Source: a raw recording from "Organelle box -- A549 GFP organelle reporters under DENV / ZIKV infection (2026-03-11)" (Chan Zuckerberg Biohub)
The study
Live A549 human lung adenocarcinoma cells, each well carrying one GFP-tagged organelle marker, were imaged in 3D every 6 h on a spinning-disk confocal in two uninfected wells and in wells given Dengue or Zika virus.

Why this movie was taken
It is one uninfected control field (well B4) from a collection that allows each marker to be compared with and without virus; it was not chosen for what it shows and may be uneventful. Left panel: GFP-tagged RPL36, a ribosome marker, as a maximum projection that may not span the cells' whole depth, shown with gamma 0.7; the brightest parts can saturate. Right panel: label-free phase of the same field, one plane, reconstructed from brightfield. 0.353 µm per pixel. Only 4 frames, at 0, 6, 12 and 18 h after the first; cells can move, divide or detach unseen between them. Contrast is fixed across movies of this marker; bleaching, drift and focus are not corrected. Fields of one well may overlap and are not independent replicates.

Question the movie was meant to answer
Without virus, what do the distribution and brightness of GFP-tagged RPL36, and the cells' shape, number and arrangement, look like over 18 h, and does any of this change?

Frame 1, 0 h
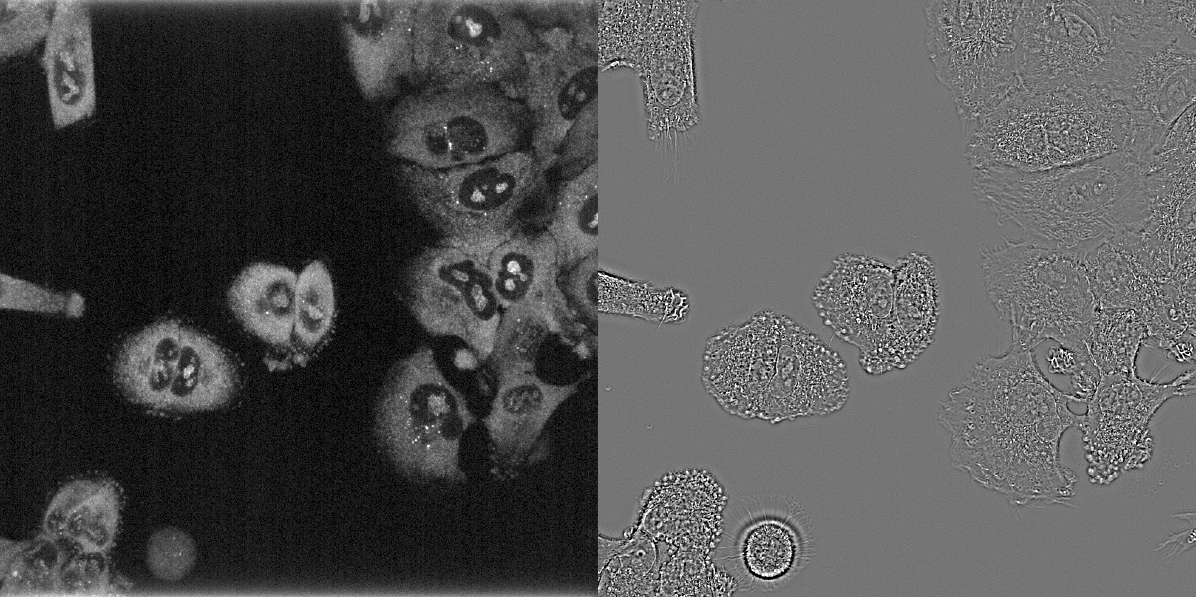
These A549 cells are making ribosomes, and RPL36-GFP marks both ends of that production line. RPL36 is a protein of the large (60S) subunit: from other work, ribosomal proteins are made in the cytoplasm, imported into the nucleus, assembled onto rRNA in nucleoli and exported within pre-60S particles (PMC5297773). The tagged protein fits that route here, filling the cytoplasm where mature ribosomes translate and concentrating in one to several nucleoli in most nuclei, while the nucleoplasm between stays dark, as expected if subunits pass through without accumulating. Dengue and Zika translate their genomes on host ribosomes, so this uninfected field shows how much distribution, brightness and cell arrangement vary without virus.

The culture is subconfluent. Flat cells form a cohesive island with gaps, while compact cells with blebbed, RPL36-containing edges sit in pairs or small groups on open substrate, roughly twice as bright as flat cells, perhaps because their cytoplasm is gathered in. The closely paired nuclei in one compact body could belong to recent daughters, two apposed cells or a binucleate cell. Fine fibres tether one rounded cell to the substrate, and its RPL36 is even, without a visible nucleus or nucleoli; it is probably in mitosis, though detaching cells also leave such fibres (PMC10165398). It is dimmer than the compact cells, probably because it rises out of the imaged depth. Nucleolar signal differs between neighbours: one island cell has a large nucleus and a smaller one beside it, both nearly without nucleoli, and a retracted cell has a small nucleus with only fine nucleolar speckles, perhaps early after division. Scattered bright puncta near some nuclei are unexplained, perhaps lysosomes or tag aggregates.

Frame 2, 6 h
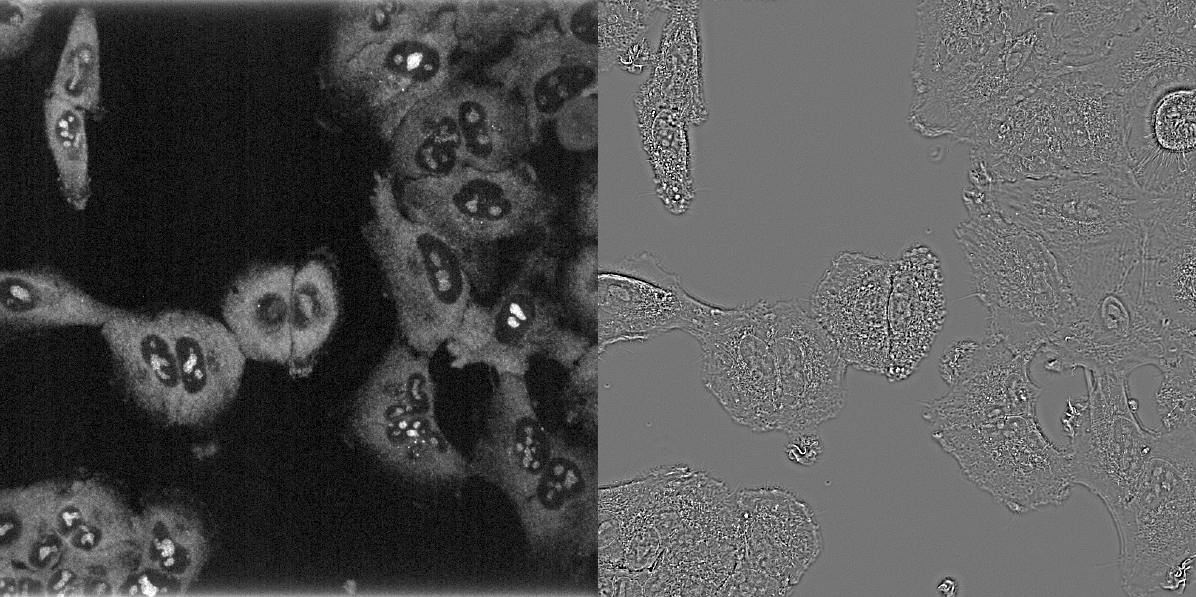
The cells are spreading and rebuilding nucleoli, some probably after division. The island cell whose two nuclear profiles nearly lacked nucleolar RPL36 now has two nuclei of more similar size, both with nucleoli, so ribosome assembly there has resumed or become visible; both profiles predate this frame, so division in this interval is not needed to explain them. The retracted cell with a speckled nucleus (about 120 µm²) has spread, and two nuclei now lie near its place. Both are larger than the earlier one. One holds a row of small nucleoli, as expected early in the cycle, before nucleoli fuse (PMC6879204); the other could be a sister or a cell that entered from outside the field.

An island-edge cell gives the stronger hint of division: its single very large nucleus with a side lobe is replaced by several closely packed, nucleolus-rich profiles. The rounded cell is gone and flat cells with nucleoli fill that corner, consistent with mitosis and respreading, though detachment is not excluded. Another round, fibre-tethered cell without a visible nucleus has appeared in the island.

The isolated cells have lost most of their blebs and linked up: one extended a process to the two-nucleus body, which now touches the neighbouring pair. Two elongated cells now lie end to end where one was visible. Phase shows a line between the closely paired nuclei but RPL36 shows no clear boundary, so one cell or two stays open. Cytoplasmic RPL36 is somewhat lower, most clearly in compact cells as they spread, and nucleoli in a few cells look brighter.

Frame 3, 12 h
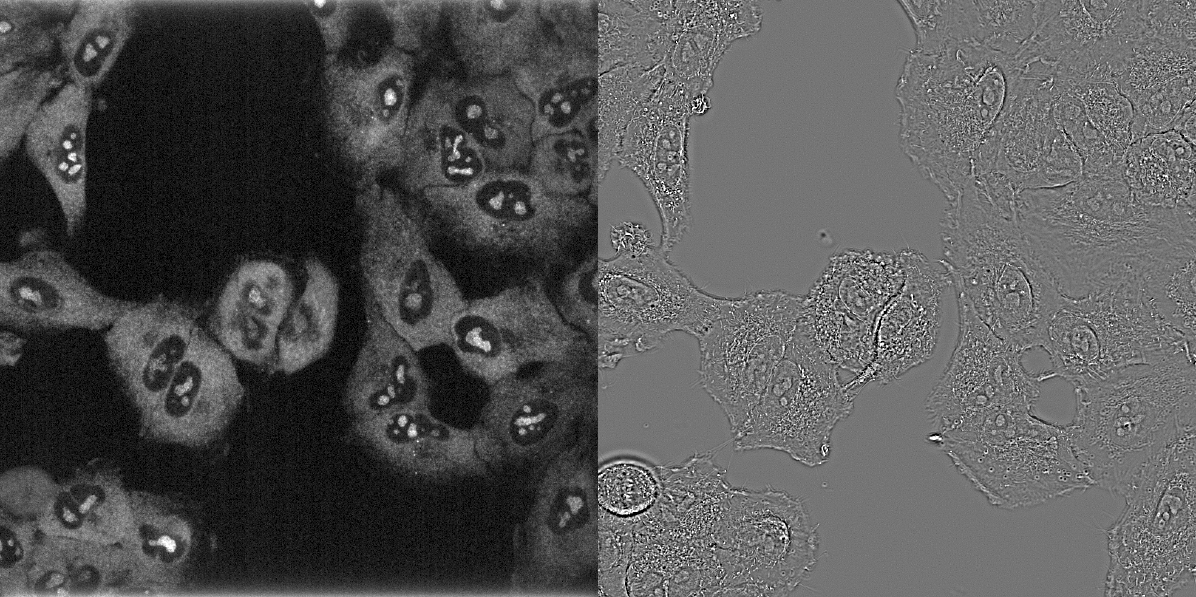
The cells are consolidating nucleoli while spreading into open space. In the lower island, the nucleus that held a row of small nucleoli at 6 h now appears to carry one bar-shaped nucleolus with a few small satellites, as expected when nucleoli fuse in the hours after mitosis (PMC6879204). A neighbour's two very bright nucleoli have likewise been replaced by one less intense body, perhaps through fusion. Fusion is not general: an upper-island cell keeps the same two nucleoli as before. These matches assume the same cells stayed nearby.

One cell of the compact central pair, which had a single visible nucleus at 6 h, now contains two nuclear areas, through nuclear division, lobing or overlap with another cell. The island's rounded cell has gone, and one compact cell with an indented nucleus and nucleoli now lies there; mitotic exit is possible, although a second daughter is not evident. A new round cell with even RPL36 and no visible nucleus has appeared in the lower group, so rounding continues without infection.

Cells have also spread in beside the two elongated cells, and the island's gaps have shrunk. The closely paired nuclei still share cytoplasm over most of their length, but a notch and a phase edge now meet between them at one side, so two tightly apposed cells have become as likely as one binucleate cell. The island-edge cluster now resolves mainly into two nuclear areas, leaving division or lobing open. Cytoplasmic RPL36 has changed little since 6 h apart from further dimming in the compact pair.

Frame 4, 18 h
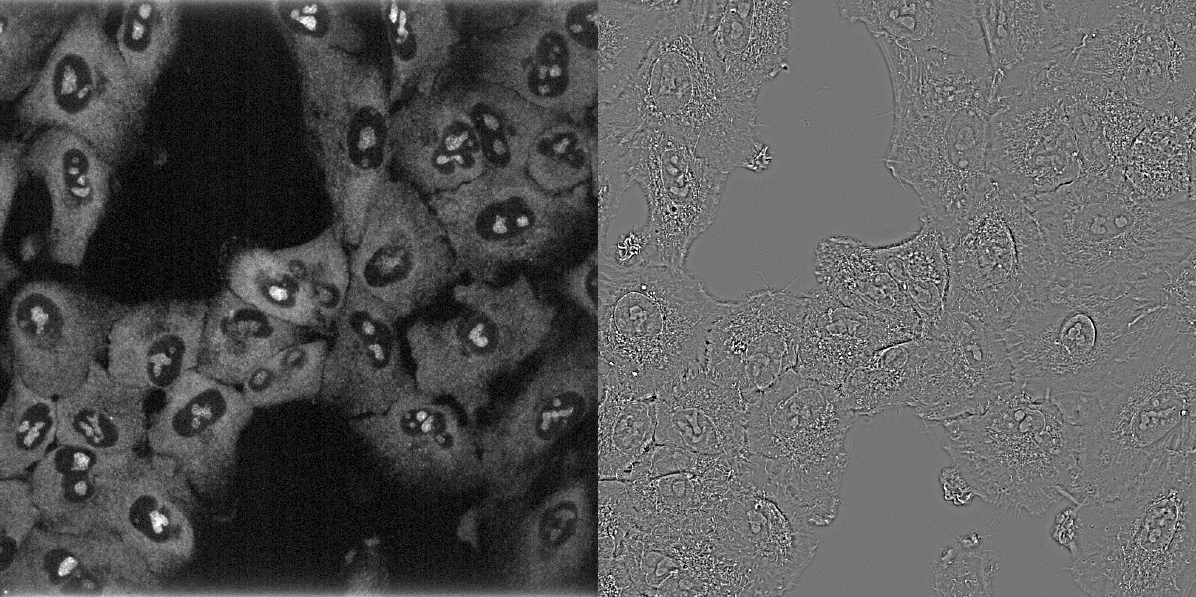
The cells are closing the culture into a continuous sheet while keeping the same ribosome distribution. The lower group has spread up to the central cells, which now also join the island, and most of the hole inside the island has filled, leaving narrow RPL36-poor seams over what phase shows as thin cytoplasm. Cells now cover roughly 85% of the field, against about 55% at the start.

The closely paired nuclei now lie in two flat cells with an RPL36-poor boundary and a small gap between them, so late-separating daughters or two tightly apposed cells fit better than a binucleate cell. The island-edge cluster has also come apart: its two nuclear areas now appear to sit in separate cells, which fits the division suspected since its single large nucleus disappeared. The round cell in the lower group is gone, and two neighbouring cells with similar, multi-part nucleoli lie just above its place, possibly its daughters, though cells also move in.

Where the compact central pair sat, there are now about four cells, through division or migration. Some have indented or several small nuclei, which contain RPL36-positive bodies. Faulty chromosome segregation might explain this; one of the pair already had two nuclear areas at 12 h.

Over 18 h the typical cytoplasmic RPL36 signal falls only modestly, by about 12%, mostly before 6 h, while nucleolar form varies widely, so nucleolar differences alone would be weak evidence of viral effects.

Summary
These A549 cells appear to keep ribosome production running while they spread and probably divide. From other work, ribosomal proteins such as RPL36 are made in the cytoplasm, join subunits in nucleoli and return to the cytoplasm in ribosomes (PMC5297773). RPL36-GFP matches that route throughout: cytoplasm and nucleoli are labelled, while most nucleoplasm stays dark.

At 0 h a cohesive island stood apart from compact, blebbed pairs and small groups. By 6 h blebs had largely gone, cells had begun to link up, and two nuclei that had nearly lacked nucleoli held them. One lower-island nucleus went from fine speckles (0 h) through a row of small nucleoli (6 h) to a bar with satellites (12 h), consistent with nucleolar fusion early in the cycle. An edge cell with one very large nucleus was replaced by a nuclear cluster and, by 18 h, apparently by two separate cells, the best hint of a division. Rounded cells with even RPL36 and no visible nucleus appeared at 0, 6 and 12 h, each in a different place, and nucleated cells lay at or beside each site by the next frame. They were probably mitotic, although no division was caught. By 18 h most groups had joined into a sheet with open areas remaining.

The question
The movie answers partly. All four frames show the same RPL36 distribution. Typical cytoplasmic signal falls by about 12%, mostly before 6 h, and two other uninfected fields fall by about 14% and 23% over 18 h. One flat cell followed through all frames falls by only about 8%, whereas a compact central cell loses over a third by 12 h as it spreads, so cell shape contributes; bleaching or focus may add to it. Nucleolar number, form and brightness vary between neighbours and over time, although some cells keep the same two nucleoli throughout.

Cell arrangement changes clearly: separate groups at 0 h are largely joined at 18 h, and cell cover rises from roughly 55% to 85% of the field, as it does in the two other uninfected fields. Visible nuclei rise from about 20 at 0 h to about 30 at 6 h and somewhat more by 18 h, through division, immigration and nuclei becoming easier to see as cells flatten. One field sampled every 6 h cannot establish division rates, and it says nothing about virus effects by itself.

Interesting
1. In one lower-island nucleus, nucleoli go from speckles to several small bodies to one bar with satellites while the nucleus enlarges from about 120 to 165 µm². This could be post-mitotic fusion, which other work shows continuing beyond 3 h after mitosis in human cells (PMC6879204); I am moderately confident, since cell identity is assumed. Imaging every 5–10 min with a histone marker and a second nucleolar marker would test it.

2. One cell of the compact central pair goes from one visible nucleus (6 h) to two nuclear areas (12 h), and about four cells occupy the pair's place at 18 h, some with indented or several small nuclei containing RPL36-positive bodies. Faulty segregation could leave separate nuclei that still build nucleoli. The shapes are fairly clear, but the cause is a guess. Faster histone imaging, then lamin and centromere staining, would separate missegregation from lobing or overlapping cells.

3. Bright cytoplasmic puncta in the island fall from about 30 at 0 h to about 15 at 6 and 12 h and a few at 18 h. They could be lysosomes containing ribosomes, tag aggregates or autofluorescence, and focus or bleaching could explain their loss. My confidence in a biological change is low. Untagged controls, LAMP1 co-labelling and full z-stacks would help.

